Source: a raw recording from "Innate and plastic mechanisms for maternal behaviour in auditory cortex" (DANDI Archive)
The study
The authors image calcium in excitatory or inhibitory neurons of the auditory cortex of female mice during pure tones, pup distress calls and altered calls, and ask how much of the cortex's sensitivity to pup calls is innate and how pup experience and oxytocin shape it. Virgins can learn to retrieve pups while co-housed with a mother and litter.

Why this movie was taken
It is one of many recordings across mice, stages and sounds. This C57BL/6 virgin is at baseline, before co-housing; she was later co-housed, tested for retrieval every 12 h and imaged again. Pitch-shifted versions of one pup call were played (the label suggests call 61f shifted by 3, 6 and 9 semitones; our reading). Sound times are not stored. In vivo two-photon imaging, one grey panel: a calcium indicator (type not recorded) in excitatory neurons, brighter as calcium rises with firing. 230 frames, about 0.256 s apart, 0-58.62 s, an excerpt from raw frames 16-249 of 980. A running mean of 5 frames (1.3 s) and slight smoothing blur fast events; remaining flickering grain is photon noise. Fixed contrast; no motion or bleaching correction; scale unknown; view may be rotated or mirrored.

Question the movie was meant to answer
Which excitatory neurons, if any, change in brightness while pitch-shifted calls are played to a pup-naive female, and when?

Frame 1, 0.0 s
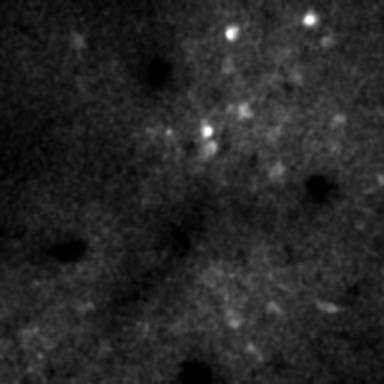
This is a patch of auditory cortex in a pup-naive virgin female, where excitatory neurons, probably pyramidal cells of the upper layers, receive sound information from the thalamus and from one another. When such a neuron fires, voltage-gated channels admit calcium, the indicator binds it and brightens, and pumps then clear the calcium over about a second. In other studies, cortical excitatory neurons fire sparsely and each prefers certain sounds, while inhibitory neurons, unlabelled here, restrain them. Shifting a pup call's pitch tests how closely these cells are tuned to its natural frequency before the female has learned anything about pups.

At this moment most of the population appears to be at low calcium: about a dozen or so somata stand faintly above a diffuse haze of dendrites and axons. Three compact cells are far brighter, but a single frame cannot separate firing from heavy indicator expression or a filled, unhealthy cell; only a rise and fall would show activity. Just beside one of them, a dimmer soma has a brighter rim around a darker centre, as expected when indicator stays out of the nucleus. The round dark gaps are probably blood vessels, and the oblique dark band the shadow of a vessel nearer the surface, so neurons there may be hidden rather than silent.

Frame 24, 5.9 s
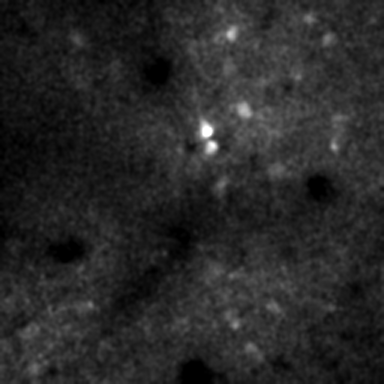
The excitatory neurons are firing in a sparse, staggered way, with different cells loading and clearing calcium at different times. A soma near the bright pair climbs from about 1 s, peaks at 2-3 s and fades by 5.9 s. A small cell above the right-hand vessel switches on by 1 s, has lost more than half of its rise by 3.8 s and is mostly cleared by about 5 s. Single cells farther away flare too, one across the upper vessel at 1.5 s and one beyond the vessel shadow at 2.3 s. Such long decays probably reflect repeated spikes plus slow calcium unbinding.

The first note's doubt can now be settled: none of the three bright cells is simply filled. One falls most of the way to background, the upper cell of the pair dims by 2-3 s and then refires, and the third holds its calcium until about 4 s before dropping by roughly a quarter. Both members of the pair rise by 3.8 s, ease, and are bright again at 5.9 s, suggesting shared input or mutual excitation. Vessels stay put while neighbours change in opposite directions, which argues against focus drift. Without sound times, evoked and spontaneous firing cannot be separated for these scattered bursts.

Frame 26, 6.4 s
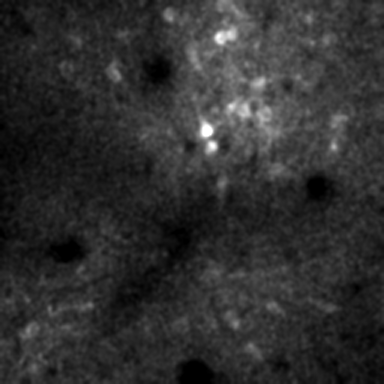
The excitatory population has moved from staggered firing to a near-synchronous event: within about half a second, calcium rises in at least six cells that were faint or invisible at 5.9 s. They include a neighbour of the uppermost bright cell, several somata beside and above the bright pair, and cells on either side of the upper vessel. One new soma has a bright rim and dark centre, as expected of an intact neuron with indicator outside its nucleus. The surrounding haze also brightens, consistent with active dendrites and axons.

Such joint recruitment points to shared drive, most likely thalamic input from a call. The rise begins about 41 raw frames into the recording; in recordings from two other mice, and in a later session of this one, the cortex also brightens most just after multiples of 40 frames (10.24 s). A clock common to separate recordings fits a programmed sound, whereas a spontaneous burst would not keep it. Recruitment is selective: the pair hardly changes, and most somata beyond the vessel shadow stay flat. The 1.3 s averaging hides firing order. Vessels hold position, but newly sharp fine processes leave a small focus shift possible; a decay in these cells would favour firing.

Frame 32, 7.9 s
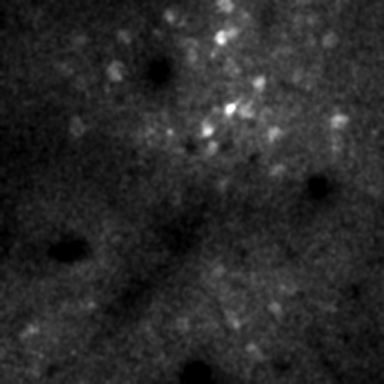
The joint event peaks and then breaks up. The haze brightens until about 6.9 s and then fades, as expected if shared drive to dendrites and axons ended and calcium was cleared. Cells diverge: the soma above the bright pair climbs steeply by 7.2 s and stays high, suggesting continued firing or slow clearance, whereas both members of the pair dim steadily. A ring-shaped soma peaks near 6.9 s and fades, while another just below it becomes distinct and persists.

Part of the late change is probably tissue moving through the focal plane. After the haze peak, a small round dark gap, probably a capillary, gives way to an oblique dark line, and fine processes beyond the vessel shadow vanish. Calcium cannot change a capillary's outline, so a small depth shift, perhaps from the animal moving, is likely. But the gap stayed round while the cells were being recruited, so the shift blurs the fading more than the rise, and the recruitment at 6.4 s is best read as firing.

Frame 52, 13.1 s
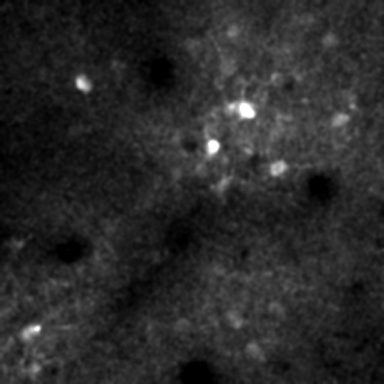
The local network first quiets, then refires with a different mix of excitatory neurons. From 7.9 to about 11 s the earlier cells and surrounding haze fade together; the upper member of the pair reaches background and stays there, so its input probably ended. During this lull a barely visible soma on the far side of the upper vessel flares alone by 11.3 s and is dimming by 13.1 s, a burst apparently independent of its neighbours.

A second group rises by 12.3 s and climbs steeply by 13.1 s: the central soma that had flared at 2-3 s, the lower member of the pair, which had also cleared and now fires again, plus a ring-shaped soma near the right-hand vessel. The soma touching the central cell, bright at 7.9 s, recovers only slightly, and part of that may be its neighbour's glow. Members of the pair that rose together earlier now part ways, and touching cells take turns. That could reflect different pitch preferences, or spontaneous bursts; without sound times neither can be chosen. Fine processes sharpen and a capillary gap looks round again, so focus may have shifted back, but these large, selective rises mostly indicate firing. Beyond the vessel shadow, only the far-corner cluster brightens clearly.

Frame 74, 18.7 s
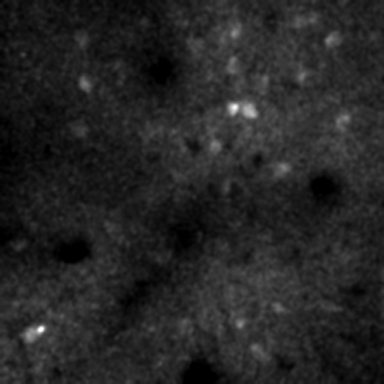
The second group's firing has ended and its calcium is clearing while activity passes to other neurons, and then the upper group is briefly recruited together again. The central soma, the lower member of the first pair and the ring-shaped soma by the right-hand vessel are brightest around 14 s, then decay at different rates: the lower pair member drops sharply by 15.9 s, while the central soma stays bright until about 17 s, probably because it kept spiking longer. A small soma beside the capillary flares only briefly near 14 s. By 15.9 s, three somata around the upper vessel join the fading cell that flared at 11.3 s, rise nearly together and dim by 18.7 s, suggesting a shared, brief input.

Between 16.1 and 17.4 s the haze between the upper and right-hand vessels rises and falls again, about a third as strongly as at 6.9 s. Several cells of that first event rise with it: the soma touching the central cell, the one beside the capillary gap that turns oblique, one next to the uppermost cell and one beside the upper vessel. The two haze peaks are 10.2 s apart, which fits a regularly repeated sound. The soma touching the central cell climbs while the central cell declines; such opposite changes are hard to explain by focus drift and fit different inputs or pitch preferences. The far-corner cluster hardly changes.

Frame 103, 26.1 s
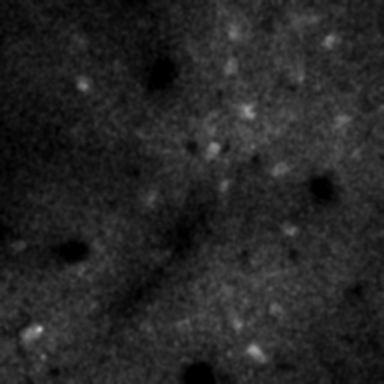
Activity passes from the touching pair to two widely separated neurons that fire strong bursts about 3-4 s apart. One member of the pair clears to near background by 22.5 s, while its partner keeps some calcium to 26.1 s, so their inputs or spiking differ. The soma on the far side of the upper vessel that flared at 11.3 s jumps again by 20.0 s, drops sharply by about 21.5 s, rises a second, smaller time near 23 s and fades by 26.1 s, so it spiked in at least two bouts. The far-corner cluster, bright since about 13 s, peaks once more near 20.5 s and then clears slowly.

Beyond the vessel shadow, a previously faint soma near the lowest vessel rises at 22.5 s, peaks at 23.6 s and decays over the next 2.5 s, so cells there that were quiet until now can also fire strongly. Near its peak, the soma between two capillaries and another just below it brighten modestly, possibly from shared drive. A faint soma below the right-hand vessel comes and goes with the sharpness of nearby capillaries, so that change is probably focal. Whether calls or spontaneous input drove the bursts remains unknown.

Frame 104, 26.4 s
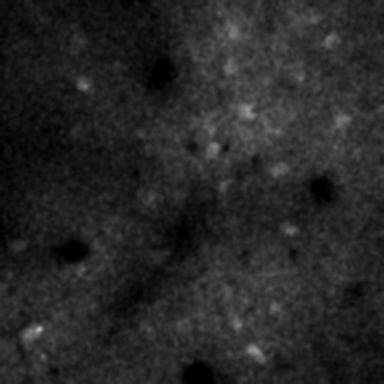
The neuropil around the upper group of neurons brightens within a quarter of a second, while most somata there stay steady or dim slightly. This is probably the start of another shared input: axons and dendrites loading calcium together before, or without, strong firing of the cell bodies. The haze rises mainly between the upper and right-hand vessels, with little change beyond the vessel shadow, so any such drive is local. It starts about 20.5 s after the event at 5.9-6.9 s and 10.2 s after the smaller one at 16-17 s, the spacing expected of a regularly repeated sound. Because each frame averages 1.3 s, the underlying change is probably sharper than it looks.

Tissue movement is a weaker alternative. The capillary gap above the right-hand vessel has an oblique outline, as at 7.9 s, but it already had it some two seconds earlier, while the haze was flat, so a depth shift does not coincide with this rise. No soma yet shows a clear new transient; steep rises in individual cells would favour firing.

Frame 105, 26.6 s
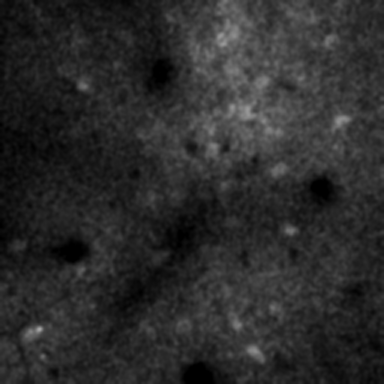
The local event is growing and now reaches a few cell bodies as well as the neuropil, so shared excitatory drive is likely. Over a quarter of a second the haze between the upper and right-hand vessels brightens again, and several faint somata emerge: one beside the oblique capillary, one touching the bright central cell, and one next to the uppermost cell. The bright central cell barely changes, while the soma between the two capillaries dims slightly, so the cells do not change in unison.

The new cells lie in the same places as those recruited at 6.4 s, as expected if a repeated input calls up the same group. The oblique capillary profile was already present two seconds earlier, when these cells were dark, so a return to that depth cannot by itself explain their appearance. Far from this group, a thin dark line beside the lower-left cluster and a ring-shaped soma near the lowest vessel sharpen as well, so a small depth change may add to the picture. These rises are still modest; a steep climb would show that the cells are firing.

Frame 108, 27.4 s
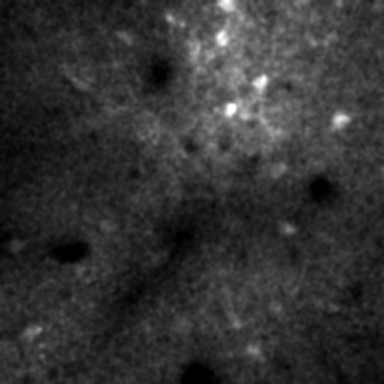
Several neurons in the upper group now load calcium steeply and together, so the event beginning at 26.4 s includes real, shared firing. The three faint somata noted at 26.6 s (touching the central cell, beside the oblique capillary and next to the uppermost cell) climb in every frame to become among the brightest here, joined by one at the field's upper edge and the soma above the right-hand vessel. A branching process, probably a dendrite, stands out below them. The central cell itself stands out less, so recruitment is selective. The 1.3 s averaging stretches any abrupt onset into such a ramp and hides firing order.

The haze is now at its peak, as strong as at 6.9 s and exactly two 10.24 s cycles after it, with the smaller rise at 17.2 s between them. That regular return of the same cells makes a call the likeliest trigger. Depth change still adds at the margins: beyond the upper vessel a compact soma gives way to a thin process, and the soma between the capillaries fades. The far-corner cluster and the cell near the lowest vessel dim as well, by clearance or defocus. A slow decay in the new cells would confirm firing.

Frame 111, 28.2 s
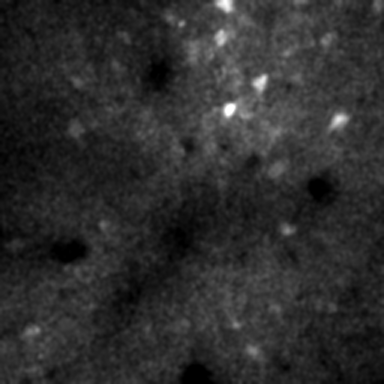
The shared input to the upper group appears to be ending, while the cell bodies it recruited stay loaded with calcium. The neuropil haze and the branching, probably dendritic, process fade together over 0.8 s. The soma touching the former central cell stays very bright, and those beside the oblique capillary, above the right-hand vessel and at the field's upper edge change little; only the one next to the uppermost cell clearly dims. Continued spiking or slower clearance in the larger soma volume could explain this difference. The 1.3 s averaging may hide a more abrupt end to the drive.

Tissue depth is also shifting: the capillary gap above the right-hand vessel darkens and becomes compact again, and beyond the upper vessel a process gives way to a compact soma while another faint soma emerges below it. Some of the haze loss may therefore be focal. However, the recruited cells stay bright as earlier capillary profiles partly return, which strengthens the case that they really fired.

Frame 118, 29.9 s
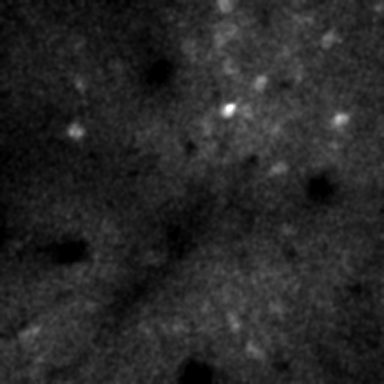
The shared event is over and its calcium is clearing cell by cell, which supports real firing in the recruited neurons. The soma beside the oblique capillary loses most of its signal by about 29.2 s and then fades slowly. Those at the field's upper edge and next to the uppermost cell also dim, as does the surrounding haze. The soma touching the former central cell stays very bright and the one above the right-hand vessel declines only gradually, so these two probably spiked longer or clear calcium more slowly.

Meanwhile, a faint soma on the far side of the upper vessel climbs steadily to about 29.4 s and then holds or eases slightly, while its neighbours stay dim. This looks like a separate, later input.

Focus still shifts a little: one small capillary gap fades and another narrows. The loss of the soma below the right-hand vessel may therefore be focal, but the staggered decays elsewhere are harder to explain that way.

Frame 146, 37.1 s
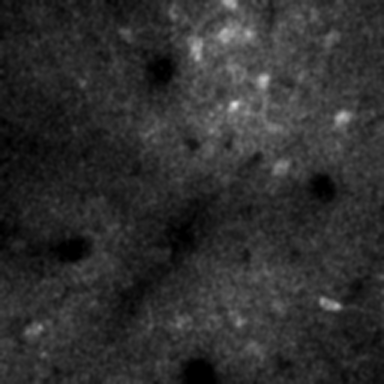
The upper group's calcium clears, single cells then fire in turn, and by 37.1 s the group is recruited again. The soma touching the former central cell falls from very bright to faint by 32.3 s, and the cell across the upper vessel is gone by 34.8 s; this clearance supports real firing in both. Around 33.5-34 s the soma between the two capillaries flares briefly. The far-corner cluster lights up at about the same time and peaks near 34.8 s, then fades, so even distant cells may share input. A soma beside the uppermost cell fires strongly on its own at about 35 s and keeps much of its calcium.

Between 36.4 and 37.1 s, several upper somata, a branching, probably dendritic process and the local haze brighten together. The haze starts up 10.2 s after its previous onset at 26.4 s, as that event followed the one at 16-17 s. A drive that returns to the same cells on so regular a schedule is most likely a repeated sound. Beyond the vessel shadow, an elongated body with a thin process, faint at 34.8 s, becomes bright, either firing or entering focus, so some depth change may add to the picture.

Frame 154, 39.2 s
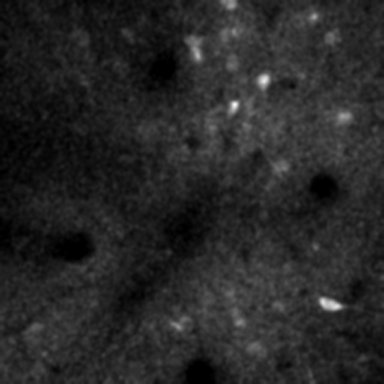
The shared drive to the upper group peaks and ends within about two seconds, leaving calcium concentrated in a few neurons. Three somata, one beside the upper vessel and two in the middle of the group, climb together to a maximum near 37.9-38.1 s. The surrounding neuropil is already fading by 38.4 s, and the branching, probably dendritic, process and several somata near the field's upper edge dim too. The three cells ease more slowly, probably through longer spiking or slower clearance from a larger volume. The haze peaks at 37.6 s, the fourth peak in a row at 10.2 s intervals, so a regularly repeated call is a likelier source than spontaneous bursts.

Beyond the vessel shadow, the elongated body keeps brightening as the upper group clears, so it does not share that timing. Its sharp, evenly filled look fits entry into focus at least as well as firing. A capillary gap darkens beside one bright soma and the oblique profile shortens then fades, so depth is shifting, and the small soma newly visible near the upper edge may be focal.

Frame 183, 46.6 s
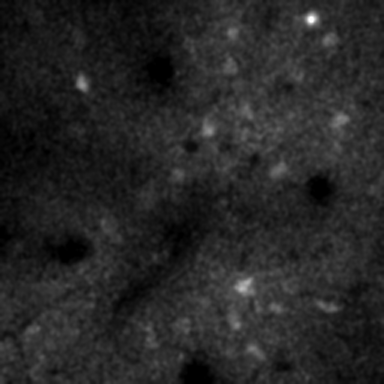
After the shared event, single neurons fire in turn. The two bright somata in the middle of the upper group clear by 41.7 s. A soma beside a capillary becomes very bright by 40.4 s, then declines from about 43 s to a faint glow. The capillary profile changes during its onset but then holds while it fades, so the decay fits calcium clearance.

On the far side of the upper vessel, a soma appears by 43.0 s, peaks near 44.0 s and fades. A thin process, probably a dendrite, brightens with it, as expected if spikes spread back into the dendrite, though a focus change could also reveal it. Beyond the vessel shadow, another soma flares by 45.3 s and begins to ease.

The small soma near the upper edge, which I suspected was focal, brightens, dims by 44.0 s and rebrightens, favouring repeated firing. The elongated body fades slowly and thins, fitting loss of focus or slow clearance. Whether calls drive this staggered sequence remains unknown.

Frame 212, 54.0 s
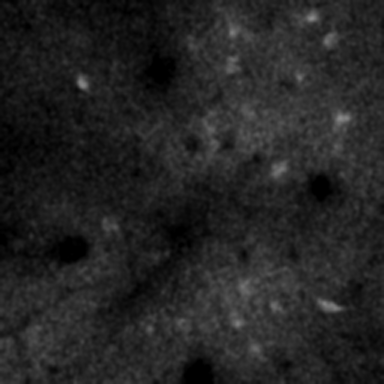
The upper group is recruited briefly again, and activity then passes to single neurons. At 47.9 s the neuropil and several somata between the upper and right-hand vessels are brighter, and one soma above the capillaries is very bright. The haze largely fades by 49.1 s, while that soma clears more slowly, to a faint glow by 50.2 s, as expected after firing. The haze rise is the weakest of five, but it comes on time: the peaks at 6.9, 17.2, 27.4, 37.6 and 47.9 s are 10.2 s apart. Two other mice, and this one in a later session, brighten at the same points of a 40-frame cycle counted from the start of each recording. That fits a programmed sound; a slow internal rhythm or self-paced movement would not keep such a clock.

The soma across the upper vessel clears by 50.2 s, becomes very bright by 51.5 s and decays through 54.0 s, one of several separate bursts in this cell and one made while most neighbours stay dim. The small soma near the upper edge fades early and stays modest, so its firing has probably slowed.

Beyond the vessel shadow, the bright soma sinks to near background at 47.9 s, returns by 49.1 s, peaks again near 52 s and is fading at 54.0 s, when the elongated body is brighter. Capillary outlines shift too, so depth probably explains part of this.

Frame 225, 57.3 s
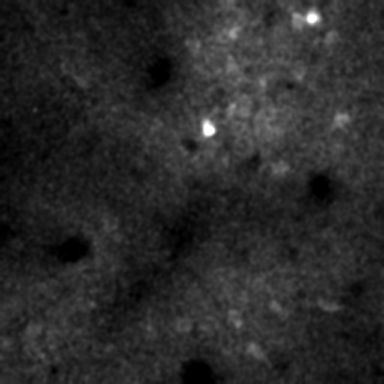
Two excitatory neurons fire strongly and for a long time while the rest of the local network is quiet, and the shared drive then returns. The soma just above the two capillaries becomes very bright by about 55 s while both capillary gaps hold, so this is firing rather than focus. It is the upper member of the first bright pair, which also fired at 40-44 s, and not the cell recruited at 47.9 s, which lies farther above. It stays near the display limit to 57.3 s, implying repeated spikes. Its thin process, probably a dendrite, shows best around 56 s, as expected if spikes spread back into it. The small soma near the upper edge also refires by 54.5 s and stays bright, reversing its earlier slowing. Neither long burst begins at a time when the group is recruited, so a cell's own input or firing mode may drive it.

The cell across the upper vessel clears, and the elongated body fades gradually.

Between 56.8 and 57.3 s the neuropil between the upper and right-hand vessels and several faint somata brighten, again 10.2 s after the previous onset. A regularly timed sound remains the best explanation; one capillary gap fades at the same time, so a little depth change may add to it.

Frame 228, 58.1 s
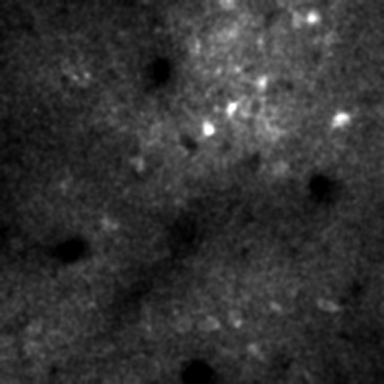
The drive suspected at 57.3 s now recruits cell bodies. Three somata in the upper group load calcium steeply and together: one just above the long-firing cell, one beside the small capillary gap and one above the right-hand vessel. All were faint and climb in every frame, as expected if an abrupt burst is stretched by the 1.3 s averaging. Meanwhile the long-firing cell and the small soma near the upper edge ease slightly, so recruitment is selective. Their own drive is probably waning, perhaps helped by inhibition, which is unlabelled here.

The haze among these cells peaks at 58.1 s, the sixth peak in a row at 10.2 s intervals since 6.9 s. A call played on a fixed schedule is the likeliest trigger, although which pitch was played is not recorded. Faint somata and fine dots sharpen across the upper vessel and near the lowest one, so depth may be changing slightly. But the capillary outlines have wandered throughout the clip, often between events, so tissue movement does not regularly accompany the firing. In other work sounds can trigger small whisker and body twitches (PMC13326863), so a movement that follows each call is still possible. The clip ends too soon to show clearance.

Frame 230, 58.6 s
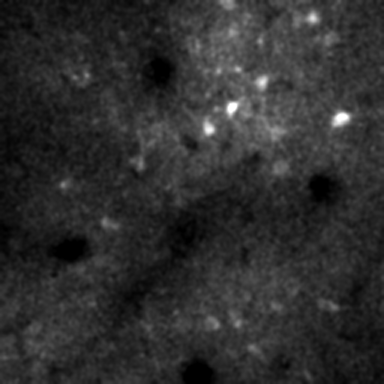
The shared drive appears to be ending, while the neurons it recruited still hold their calcium. Over half a second the haze of dendrites and axons between the upper and right-hand vessels fades, but the soma just above the long-firing cell and the one above the right-hand vessel stay near the display limit, and the one beside the small capillary gap holds. The same order followed the 26.4 and 37.1 s events, probably because somata spike longer or clear calcium more slowly than thin processes. The long-firing cell and the small soma near the upper edge keep dimming, so their own bursts are probably over.

Depth still shifts: the oblique capillary profile shrinks, a thin process sharpens across the upper vessel, and faint somata near the lowest vessel blur. Part of the haze loss may therefore be focal. A small soma farther across the upper vessel brightens modestly, from firing or focus. The clip ends before the recruited cells clear. The event's place in a strict 10.2 s series points to a repeated call as its trigger, but which version of the call was played remains unknown.

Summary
Excitatory neurons in this auditory cortex combine shared and cell-specific input, and spiking loads each with calcium that it then clears. Many fired sparsely and in turn: for example, touching neighbours at 13-22 s, a cell beyond the vessel shadow at 23.6 s, one across the upper vessel at 11.8, 20.0, 44.0 and 51.7 s, and the soma just above the capillaries at 0-7, 40-44 and about 55-58 s. That last cell and the small soma near the upper edge were already bright at 0.0 s, then switched off and refired.

Superimposed on this, neuropil and several somata of the upper group brightened together six times, with haze peaks at 6.9, 17.2, 27.4, 37.6, 47.9 and 58.1 s, always 10.2 s apart; those at 17.2 and 47.9 s were weak. After each event whose end is seen, the haze faded first while recruited somata stayed loaded, then cleared over seconds. Changing capillary outlines show that tissue depth wanders, but not in step with the events, so it can explain faint cells better than the shared recruitment. Inhibition, unlabelled here, may limit who fires.

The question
The movie answers most of this. Sound times are not stored, but the shared events fall at the same point of a 40-frame (10.24 s) cycle counted from the start of the recording, and brightening in two other mice and in a later session of this mouse favours the same point. Spontaneous bursts would not keep such a clock, so these events are very probably evoked by the sounds, directly or through a small movement that sounds can trigger (PMC13326863). Four cells of the upper group rose at every event: the soma touching the former central cell, the one beside the oblique capillary, one next to the uppermost cell and one beside the upper vessel. The soma at the field's upper edge rose at all but the 17.2 s event, and the one above the right-hand vessel mainly at 6.9, 27.4 and 58.1 s. So a pup-naive female's cortex already responds to these sounds. Cells across the upper vessel and those beyond the vessel shadow fired off this schedule, and their trigger is unknown. Which pitch was played when is not recorded, so preference among the shifts cannot be judged.

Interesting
1. The upper group follows a 10.2 s clock, but response size varies about fourfold, and the two weakest events are three cycles apart. A short repeating list of pitch shifts, one of them less effective, would give this; so would chance, with only two rounds seen. The timing is secure, the pitch idea is a guess. The stimulus log and the whole recording would test it, with face or body video to separate hearing from sound-triggered movement.

2. Touching somata behave differently: one rises at every cycle, while its neighbour fires mainly at 2-3 and 13-17 s and declines as the first one rises near 17 s. This could mean different sound preferences in adjacent cells, as local tuning in mouse auditory cortex is known to be mixed (PMC7269667), or local competition. The timing difference is fairly secure, the tuning guess weak. Tone and pitch-shift tuning for each cell, with repeats, would test it.

3. The cell above the capillaries stays bright for about three seconds and dims as its neighbours are recruited at 57.3-58.6 s, much as it did at 6.4-7.9 s. Persistent firing ended by sound-driven inhibition is possible, but two examples could be coincidence. Cell-attached recording during imaging, with inhibitory neurons labelled or silenced, would help.

